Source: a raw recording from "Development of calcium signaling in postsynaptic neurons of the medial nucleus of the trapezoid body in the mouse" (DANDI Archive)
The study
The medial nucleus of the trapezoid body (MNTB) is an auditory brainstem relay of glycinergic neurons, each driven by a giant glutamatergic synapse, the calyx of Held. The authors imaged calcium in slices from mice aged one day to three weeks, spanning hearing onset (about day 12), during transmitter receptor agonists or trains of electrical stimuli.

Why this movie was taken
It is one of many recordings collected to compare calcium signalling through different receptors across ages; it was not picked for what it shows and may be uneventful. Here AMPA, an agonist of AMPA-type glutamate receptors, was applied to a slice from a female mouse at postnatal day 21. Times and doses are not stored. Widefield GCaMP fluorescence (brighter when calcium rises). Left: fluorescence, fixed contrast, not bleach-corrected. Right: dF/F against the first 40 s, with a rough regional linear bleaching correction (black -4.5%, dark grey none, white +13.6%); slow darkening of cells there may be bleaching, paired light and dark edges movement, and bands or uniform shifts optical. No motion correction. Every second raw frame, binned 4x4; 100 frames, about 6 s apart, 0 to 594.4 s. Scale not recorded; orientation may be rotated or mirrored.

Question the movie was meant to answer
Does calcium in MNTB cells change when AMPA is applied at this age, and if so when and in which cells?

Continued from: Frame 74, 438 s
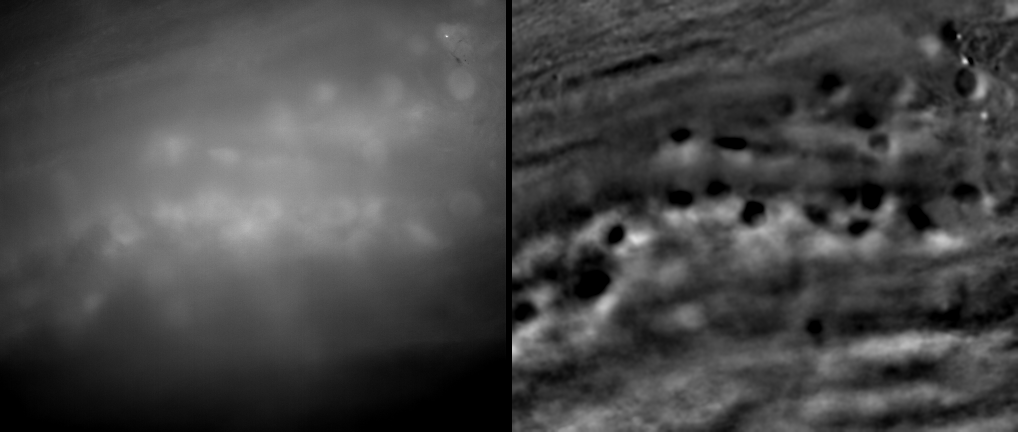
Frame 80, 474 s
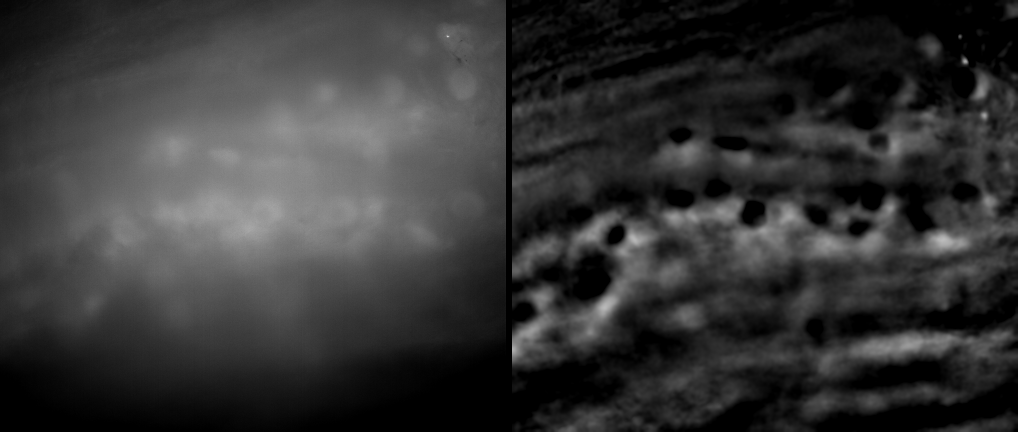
The MNTB neurons remain near rest, with no second AMPA-evoked calcium rise about five and a half minutes after the response began. From 438 to 468 s the large oval cell's interior and both rows of somata dim only slightly, together with the glow between them, as bleaching or slow optical drift would produce.

At 474 s signal drops within one frame, most strongly toward the tissue margins and around the outer upper-row cells, and hardly at all around the lower row. Calcium clearance from principal neurons should act mainly on somata and proceed gradually. The drop instead repeats the horizontal banding that darkened the margins at 18-48 s, before any response, and again at 156 s, so it is a recording or illumination effect. Its recurrence without a somatic rise confirms that the margins said nothing about calcium at 156 s; the glow that rose between the rows then is separate, because these bands do not brighten it. The somata have crept by about a twentieth of a soma width since 438 s. Small residual calcium loads remain unreadable.

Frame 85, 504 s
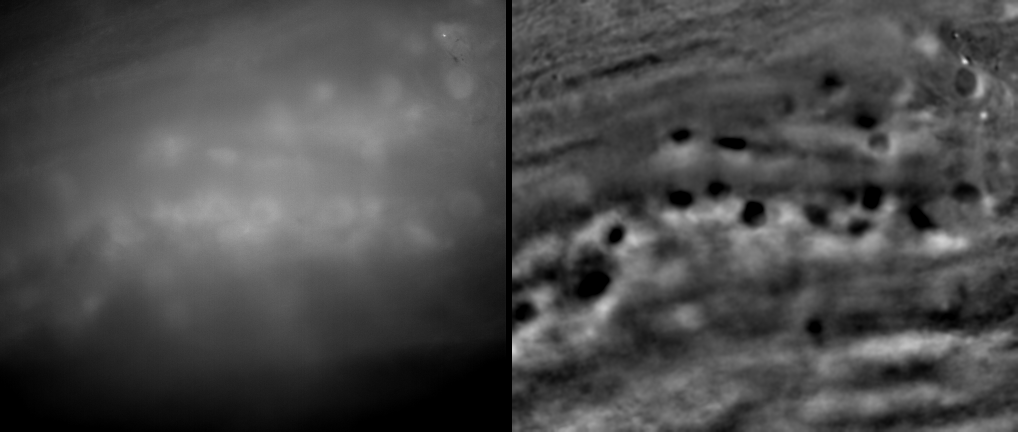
The MNTB neurons stay near rest, with no second AMPA-evoked calcium rise about six minutes after the response began. The drop at 474 s largely reverses within one frame. Signal then changes little until 498 s, before lifting again at 504 s in both rows of somata, the glow between them and the margins without visible cells. Calcium entry through AMPA receptors or voltage-gated channels should favour the principal neurons, so a shared change in illumination or focus explains both lifts better. The quick rebound also confirms that the 474 s fall was not calcium clearance.

At 504 s the dark area over the large oval cell lightens toward the level of its surroundings, and several upper-row dark patches shrink. The cells have by then slipped back sideways by about a tenth of a soma width since 474 s, partly over their old positions, and the whole field has brightened, so both effects can pale the patches without calcium. Most somata gain almost nothing over the tissue beside them; small rises in a few cells near the outer upper row cannot be excluded, because those cells are now blurred.

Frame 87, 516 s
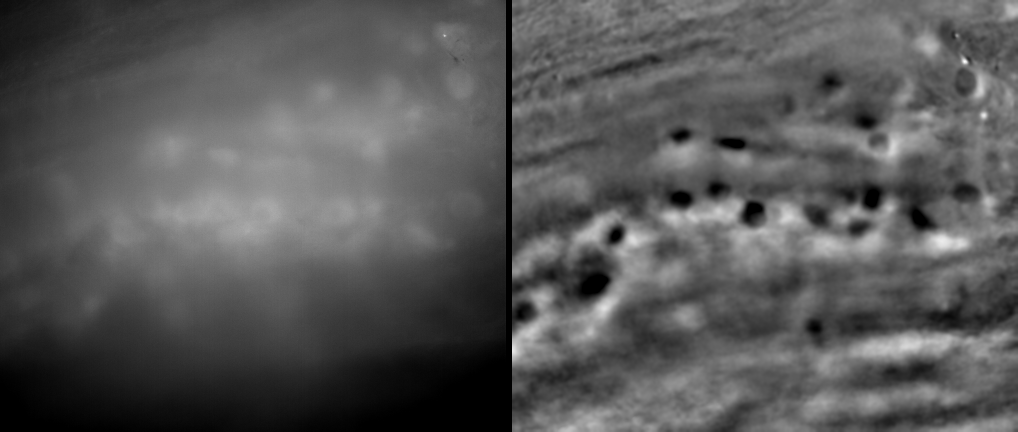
The MNTB neurons stay near rest, with no second population calcium rise a little over six minutes after the response began. The lift seen at 504 s does not reverse; signal creeps slightly higher over both 6 s steps, most visibly around the outer upper-row cells, the end of the lower row near them and the cell-poor tissue beyond. Several dark patches there become a little paler, but they do so along with the tissue around them. Renewed entry through AMPA receptors or voltage-gated channels should make principal neurons stand out from that tissue, and nearly all do not, so a slow focus or illumination drift remains the likelier cause.

The rounded upper-row cell nearest that end is a possible exception, gaining about one point over its surroundings. Its outline has merged with blurred light beside it, so another cell drifting into view explains this as well as calcium would. The tissue itself moves little between 504 and 516 s. A small calcium change shared by somata and neuropil cannot be excluded.

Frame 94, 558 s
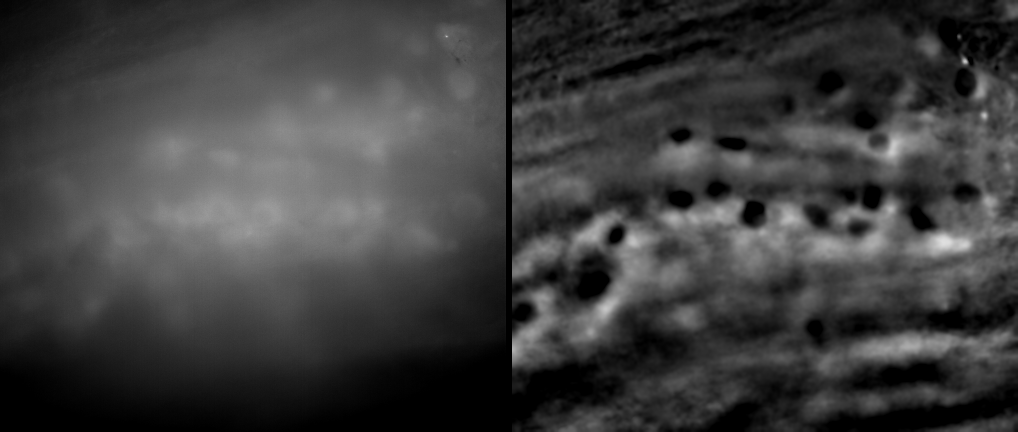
The MNTB neurons stay near rest, with no second AMPA-evoked calcium rise nearly seven minutes after the response began. From 516 to 552 s both rows of somata barely change, apart from a slight darkening in the second half that the tissue between them shares. Entry and clearance therefore probably remain balanced at a low level.

At 558 s signal drops within one frame, most strongly at the tissue margins and around the outer upper-row cells, while the glow along the lower row is largely spared. Calcium extrusion should act on principal neurons rather than cell-poor margins, and should be gradual. The drop is the same horizontal banding seen at 474 s, at 156 s and repeatedly before the response, so it is a recording or illumination effect. It does not undo the evidence for a diffuse calcium signal at 156-174 s, because the bands leave the middle of the field unchanged and cannot brighten it. The somata meanwhile advance by a little under a tenth of a soma width; the outer upper-row dark patches look larger because the tissue over these imprints has darkened, which needs no cell swelling.

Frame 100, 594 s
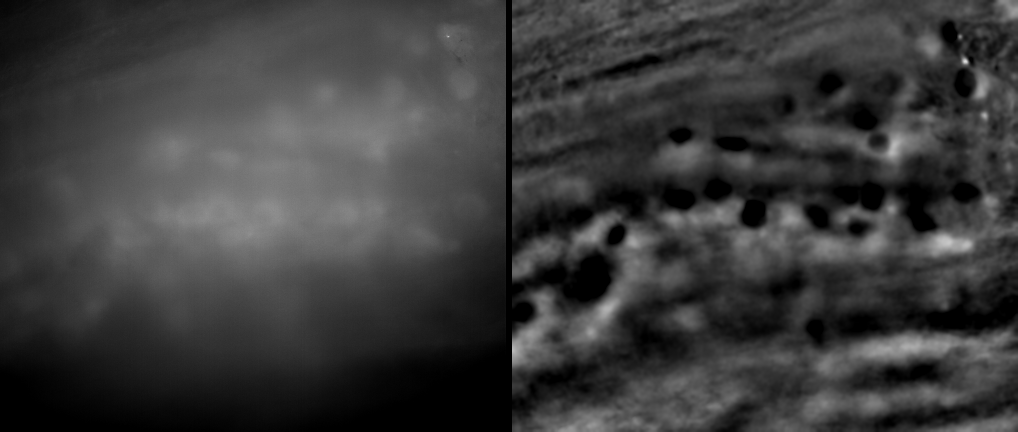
The MNTB neurons end the recording near rest, with no second population calcium rise about seven and a half minutes after the response began. The margin-weighted drop at 558 s reverses within one frame, as the earlier bands did. Both rows of somata then stay nearly level until a slight dimming at 594 s, which the glow between and below them shares. Illumination, focus or bleaching explains this better than renewed extrusion. The somata still creep slightly; they finish about three-quarters of a soma width from where they began, and farther apart.

Across the movie, calcium changed convincingly once: about three-quarters of the visible somata, in both rows, rose together by 150 s, crested between 150 and 174 s, and mostly returned to their earlier contrast with the tissue by about 210-240 s. A few cells did not join the step. The absence of a later rise fits AMPA washout, receptor desensitisation or effective clearance, but without application times these cannot be separated. Defocus and bleaching leave the last part of recovery uncertain in individual cells.

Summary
MNTB principal neurons normally receive glutamate from a calyx of Held; bath AMPA should activate their receptors directly. In other work these synaptic receptors are themselves calcium-permeable [PMC6961283], and mouse MNTB neurons just after hearing onset carry L-, P/Q-, N- and R-type calcium currents that depolarisation could recruit [PMC3289649]. Buffers, pumps, exchangers and mitochondria oppose the rise.

From 0 to 144 s the neurons showed no convincing calcium rise, although the slice shifted at 66–78 s and glided from about 84 to 108 s. Between 144 and 150 s most somata in both rows brightened as whole cells. The glow between the rows followed, climbing until 174 s. Somata crested between 150 and 174 s, later toward the tissue edge, then declined; by about 210–240 s most stood out from the tissue no more than before. One lower-row neuron brightened again from about 204 to 264 s, but it was also coming into focus. No second population rise followed. The margin darkening at 156, 474 and 558 s was horizontal banding already present at 18–48 s. By 594 s bleaching, drift and defocus had blurred most somata.

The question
The movie largely answers the question. Calcium rises in MNTB neurons at P21: 16 of the 21 somata that could be followed step up by about 5–10% between 144 and 150 s, including the large oval cell near the tissue edge, most rounded upper-row cells and the brightest lower-row cell. Five show no matching step even when followed to their displaced positions: the flat upper-row cell, two other upper-row cells, and a lower-row cell toward each end. Another AMPA recording from the same mouse shows somata brightening at nearly the same time, and an electrically stimulated one shows no such shared step. This supports a drug-timed response, but without application times or a blocker, attribution to AMPA remains inferred and latency cannot be given. True amplitude, the receptor or channel route, and the final completeness of recovery are also uncertain.

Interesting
First, onset was shared within about 6 s, but the crest was not: cells away from the tissue edge peaked at about 150–162 s, cells near it at 168–174 s. Agonist access, desensitisation or extrusion may vary along the nucleus, or focus tilted. Confidence is high for shared onset, low to moderate for the gradient. Motion-corrected confocal imaging, local AMPA puffs and cyclothiazide would test this.

Second, the diffuse signal lagged the somata. Most somata were near plateau by 150–156 s, while glow between the rows rose about 12% from 144 to 174 s, much more than in some cell-poor tissue. Deeper cells, dendrites or neuropil may load later; scattered light contributes. Confidence is moderate that the glow is partly calcium, low for its source. Optical sectioning with a calcium-independent reference fluorophore would separate these.

Third, neighbouring cells differed sharply, and some non-responders were bright at rest. They may be calcium-loaded, strongly buffered, or lack receptors; confidence in any one cause is low. Parvalbumin and GluA4 staining after imaging, with a high-potassium challenge, would discriminate.

The cells also spread apart by several percent by the end, mainly across the rows. This began before the response, occurred in the same mouse's electrically stimulated slice, and was absent in AMPA recordings from two other mice, so slice relaxation or drift is likelier than AMPA-driven swelling.

